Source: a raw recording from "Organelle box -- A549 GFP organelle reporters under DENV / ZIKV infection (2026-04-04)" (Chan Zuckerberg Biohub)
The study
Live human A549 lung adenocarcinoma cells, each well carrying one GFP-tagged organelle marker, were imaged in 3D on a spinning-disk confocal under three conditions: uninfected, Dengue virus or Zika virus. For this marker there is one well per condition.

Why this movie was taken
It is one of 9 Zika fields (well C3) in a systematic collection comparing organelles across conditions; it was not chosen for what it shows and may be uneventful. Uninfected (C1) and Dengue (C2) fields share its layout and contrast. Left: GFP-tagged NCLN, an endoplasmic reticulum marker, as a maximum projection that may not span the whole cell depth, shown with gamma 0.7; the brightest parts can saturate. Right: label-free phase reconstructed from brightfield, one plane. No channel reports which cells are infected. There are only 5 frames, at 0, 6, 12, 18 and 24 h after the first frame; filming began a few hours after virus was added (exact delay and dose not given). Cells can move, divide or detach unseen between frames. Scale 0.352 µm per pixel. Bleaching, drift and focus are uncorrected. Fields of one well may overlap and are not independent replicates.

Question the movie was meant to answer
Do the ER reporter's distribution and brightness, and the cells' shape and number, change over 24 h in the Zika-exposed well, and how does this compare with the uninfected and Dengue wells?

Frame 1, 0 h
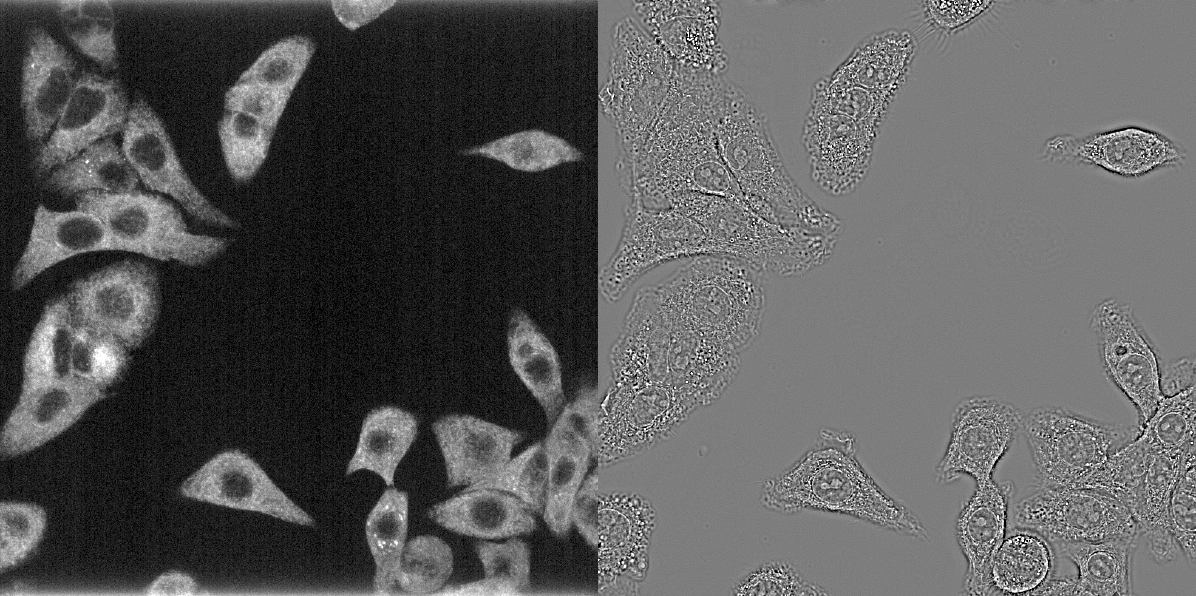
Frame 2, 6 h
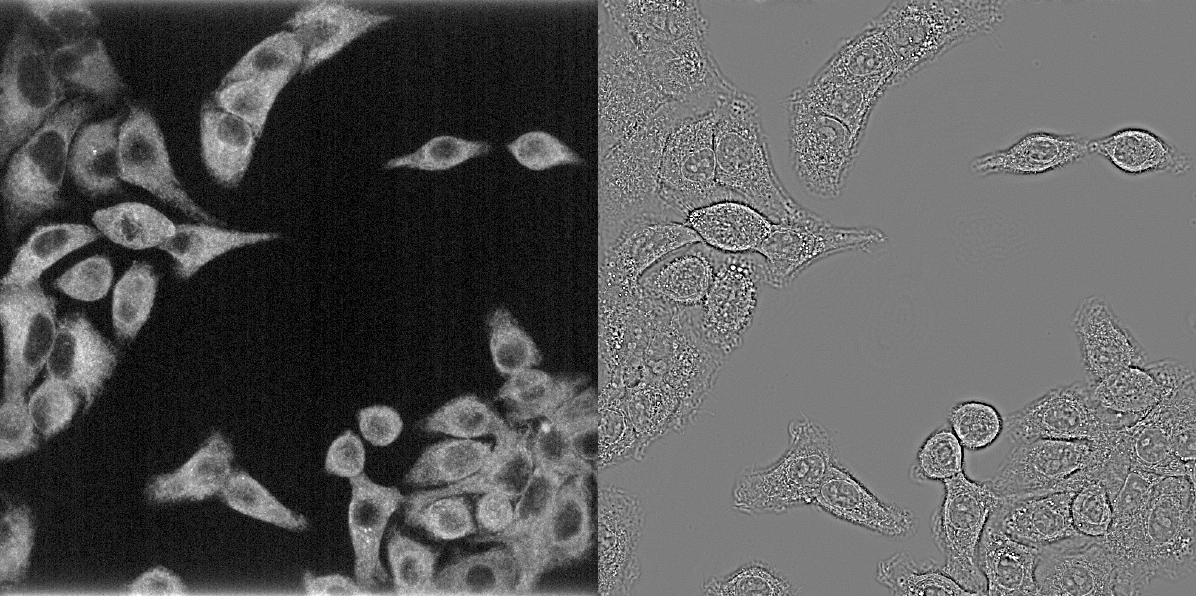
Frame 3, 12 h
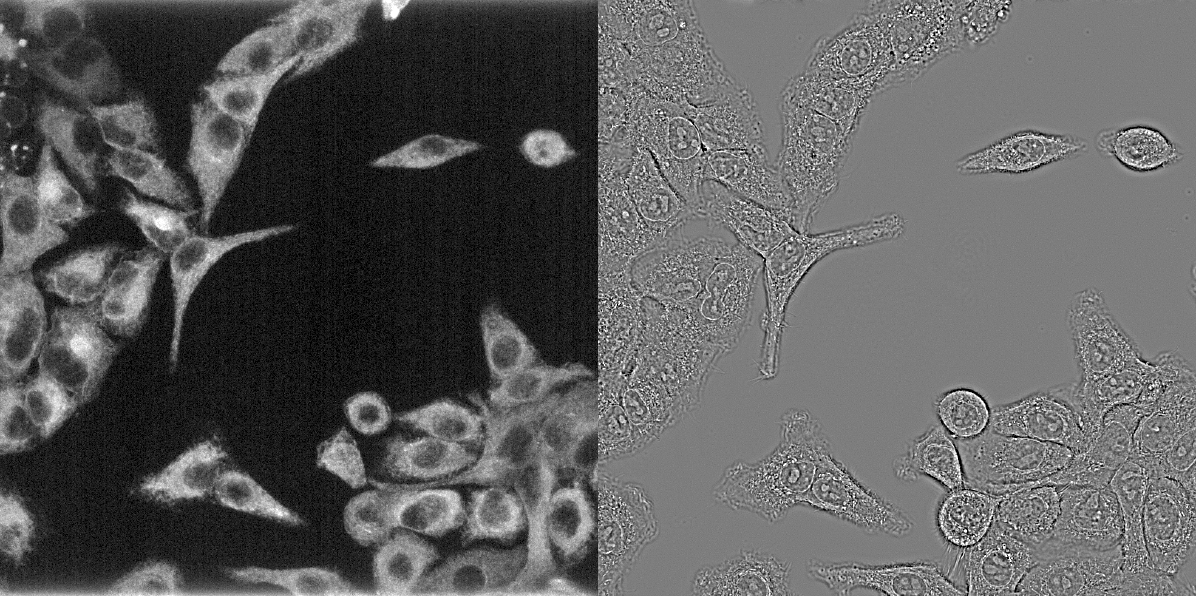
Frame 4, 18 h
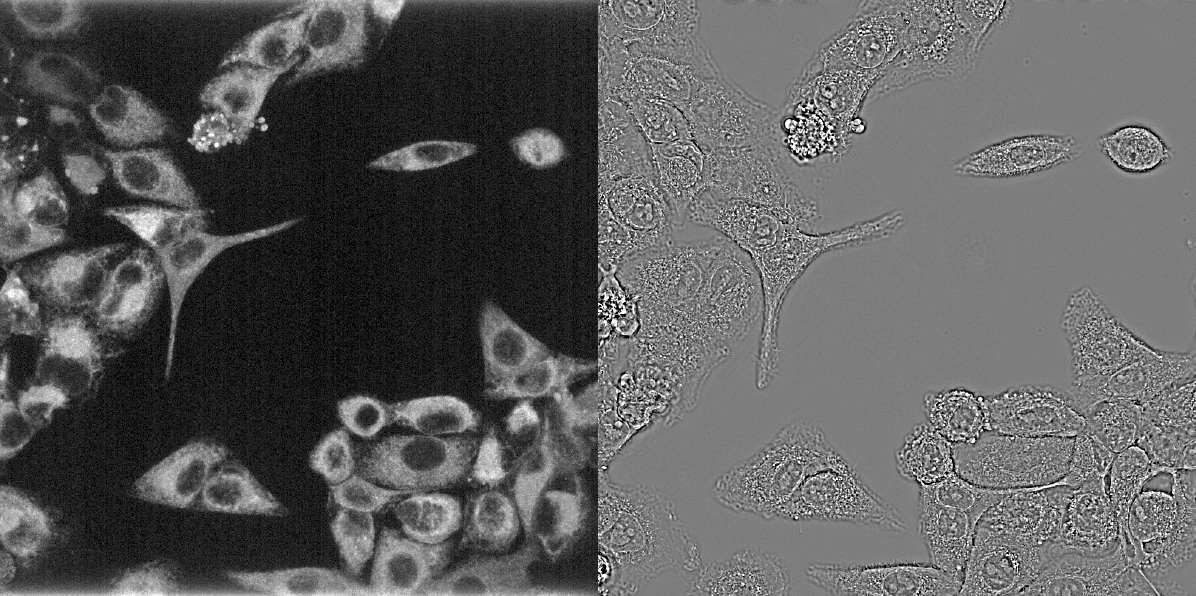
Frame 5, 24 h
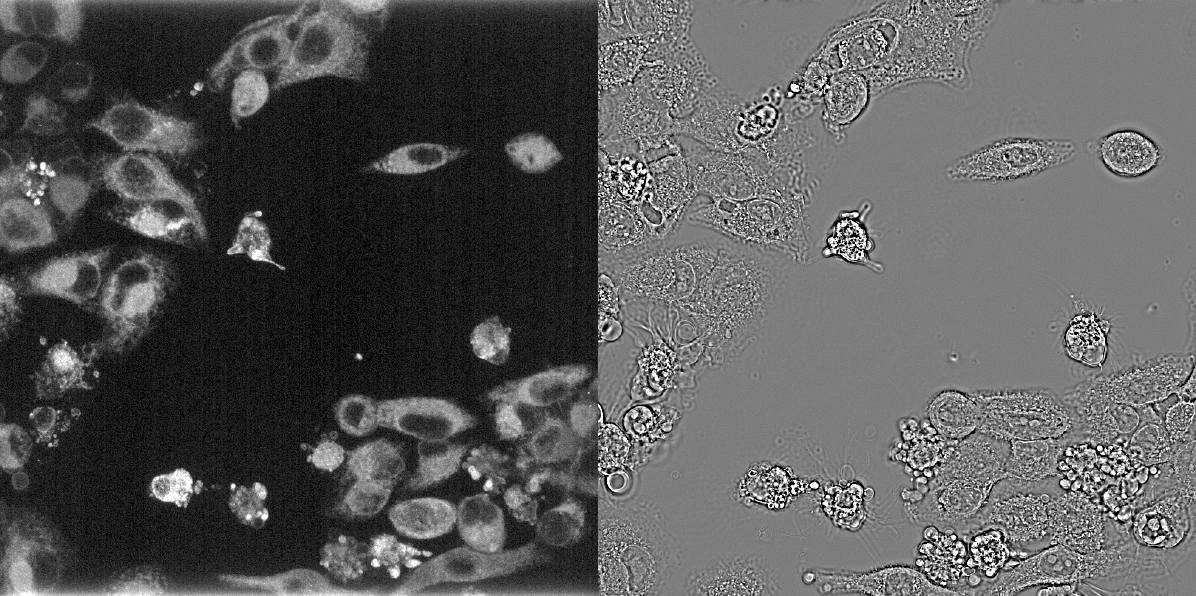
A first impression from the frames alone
NCLN separates into a smooth, bounded juxtanuclear mass and a sparse stringy outer network that coexist for about 12 h in living cells. Seen: at 12 h NCLN condenses against one side of the nucleus. By 18 h the outer cytoplasm holds only sparse strands, although phase still shows it spread. By 24 h two masses are smoother and more sharply bounded, and the nuclei are indented around them. Known: flaviviruses gather ER membrane beside the nucleus for replication, and NCLN belongs to a translocon complex for multi-spanning proteins. Inference: the ER may divide into two domains, with NCLN retained in the dense one, where viral multi-spanning proteins would be made. That would make NCLN a candidate participant rather than a passive marker. The frames cannot separate NCLN enrichment from simple crowding of all ER membrane, from ER stress, or from an effect of the tag.

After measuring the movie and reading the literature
Zika-exposed cells heap their ER beside the nucleus
In three neighbouring cells of a Zika-exposed well, the ER protein NCLN gathered into a compact mass beside the nucleus while the rest of the cell kept only a thin network, which looks like the ER concentration already published for Zika-infected cells.

What cannot be tested comes first. No stain shows which cells are infected, no second ER marker is present, and each condition is one well. The cause of the masses and any special role of NCLN are therefore untested.

What is seen is clear. At 6 h the three cells are compact or rounded and NCLN fills them evenly. By 12 h it gathers on one side of the nucleus in 3 of 3; by 18 h much of the remaining cytoplasm in A and B holds only thin strands; by 24 h the masses are more even and their edges sharper. A and B remain spread in phase.

In A, B and C the brightest 22% of the outline held 0.28-0.30 of the signal at 6 h and 0.45, 0.55 and 0.43 at 24 h; seven hand-picked uninfected cells gave 0.31-0.40. B's last value is inflated by a larger outline and C's margin is small. Total signal did not rise steadily, which suggests redistribution. Other single-cell measures overlapped uninfected cells: mass-to-rest ratio, edge gradient and, slightly, area fraction.

At field level, strict bounded masses were scored at 10 of 42 spots in three Zika fields, 4 of 14 in one Dengue field and 0 of 28 in two uninfected fields; with looser cases 16, 4 and 4. These are selected spots, not a census, and the hiding of labels was imperfect. A juxtanuclear patch was also present in a neighbouring cell at 0 h.

Could the processing have made it? Saturation and the gamma display did not, in A and B. Maximum projection favours thick regions and may miss some depth, which could exaggerate the thin outer network, but neighbours in the same frames keep even ER, and phase shows A and B spread. Six-hour gaps hide how the masses assemble.

The nearest paper I opened followed the same reorganisation live in Zika-infected HeLa cells: thinner networks and about half the ER in perinuclear compartments of 50-300 square microns containing viral RNA and proteins. One-sided clusters of Zika replication vesicles are reported in A549 cells, with aggresome features. The masses here, 108-128 square microns at 24 h, fit. I put a known ER replication compartment at about 75% for these cells, with ordinary polarity or post-division respreading the main rival.

The idea that NCLN is selectively retained there gains no support: its share in the dense region is not clearly above the published value for a generic ER marker. What is left as new is only NCLN as marker, live, in A549.

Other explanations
1. NCLN selectively retained in a viral translation domain (the first reader's inference; would be an addition to the best explanation), about 10%. For: NCLN belongs to a multipass translocon (abstracts). Against: no sign of it; the share in the dense region (0.43-0.45 in A and C, 0.55 in B with an inflating outline) is not above the published 50.9% for a generic ER marker, a rough cross-study comparison. Untested.
2. Aggresome-like or ER-stress response. For: asymmetric clusters in Zika-infected A549 carry aggresome features. Against as a stress-only cause: thapsigargin did not change ER shape overtly in another line. May coexist with the best explanation; about 8% as the sole cause.
3. Ordinary centrosomal ER polarity, respreading after division, or tag effect. For: milder one-sided ER in uninfected cells (4 of 28 spots), A-C had just rounded or divided at 6 h, and a juxtanuclear patch was present at 0 h. Against: 0 of 28 strict masses in uninfected fields. About 10%.
4. Thickening of rounding or dying cells. Against: A and B stay spread in phase. C is less clear. About 4%.
5. Projection or display artefact, about 3%: clipping and gamma are excluded for A and B; neighbours in the same frame keep even ER, against bleaching or global defocus. A projection that misses part of the cell depth is not excluded as a contributor to the thin outer network.

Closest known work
Nearest, opened: PMC10754076 (2023). Live Zika-infected HeLa cells with a general ER membrane marker: ER networks become sparser and ER concentrates in perinuclear compartments of 50-300 square microns holding 50.9% of ER (26.7% in control regions), with dsRNA and NS proteins; similar for Dengue. Same here: sparse network plus dense perinuclear mass, seen live, in both virus wells; masses 108-128 square microns at 24 h. Different: A549, NCLN, no viral stain.
Opened: PMC13288479 (2026). A549 and neural progenitors: Zika and West Nile replication vesicles cluster on one side of the nucleus with aggresome features; calnexin ER concentration is described for West Nile. Fixed cells, no NCLN.
Opened: PMC7708840 (2020). Zika, U87: dense crescent of central ER with luminal and Sec61beta markers overlapping dsRNA. Fixed cells.
Opened: PMC13517270 (2026). ER-derived Zika compartment beside the nucleus; NS3 alone makes a similar one.
Abstract only: PMC8699624, toroidal Zika viroplasm and microtubules; PMC9640912, live ER reporter in Dengue; PMC7505659 and PMC9630114, multipass translocon; PMC6756788, EMC and flavivirus polyproteins.
What is left as new: only the marker, NCLN, followed live in A549.

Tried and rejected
- First automatic detector: kept 7-27% of the foreground, found 0 masses at 24 h in the main movie although they are visible; its null is not used.
- Local-contrast spot counts, ratio above 2.6 at 24 h: Zika 9, 15, 22; Dengue 10; uninfected 5, 7. At 18 h: Zika 17, 18, 18; Dengue 11; uninfected 3, 10. They also pick thick round cells, and the main field falls from 17 to 9 between 18 and 24 h, so they are weak support. The same finder recovers A and B but not C.
- Mass-to-rest ratio, area fraction and edge gradient as discriminators: uninfected cells overlap.
- Sixth other movie: limit reached. One script failed on an import.

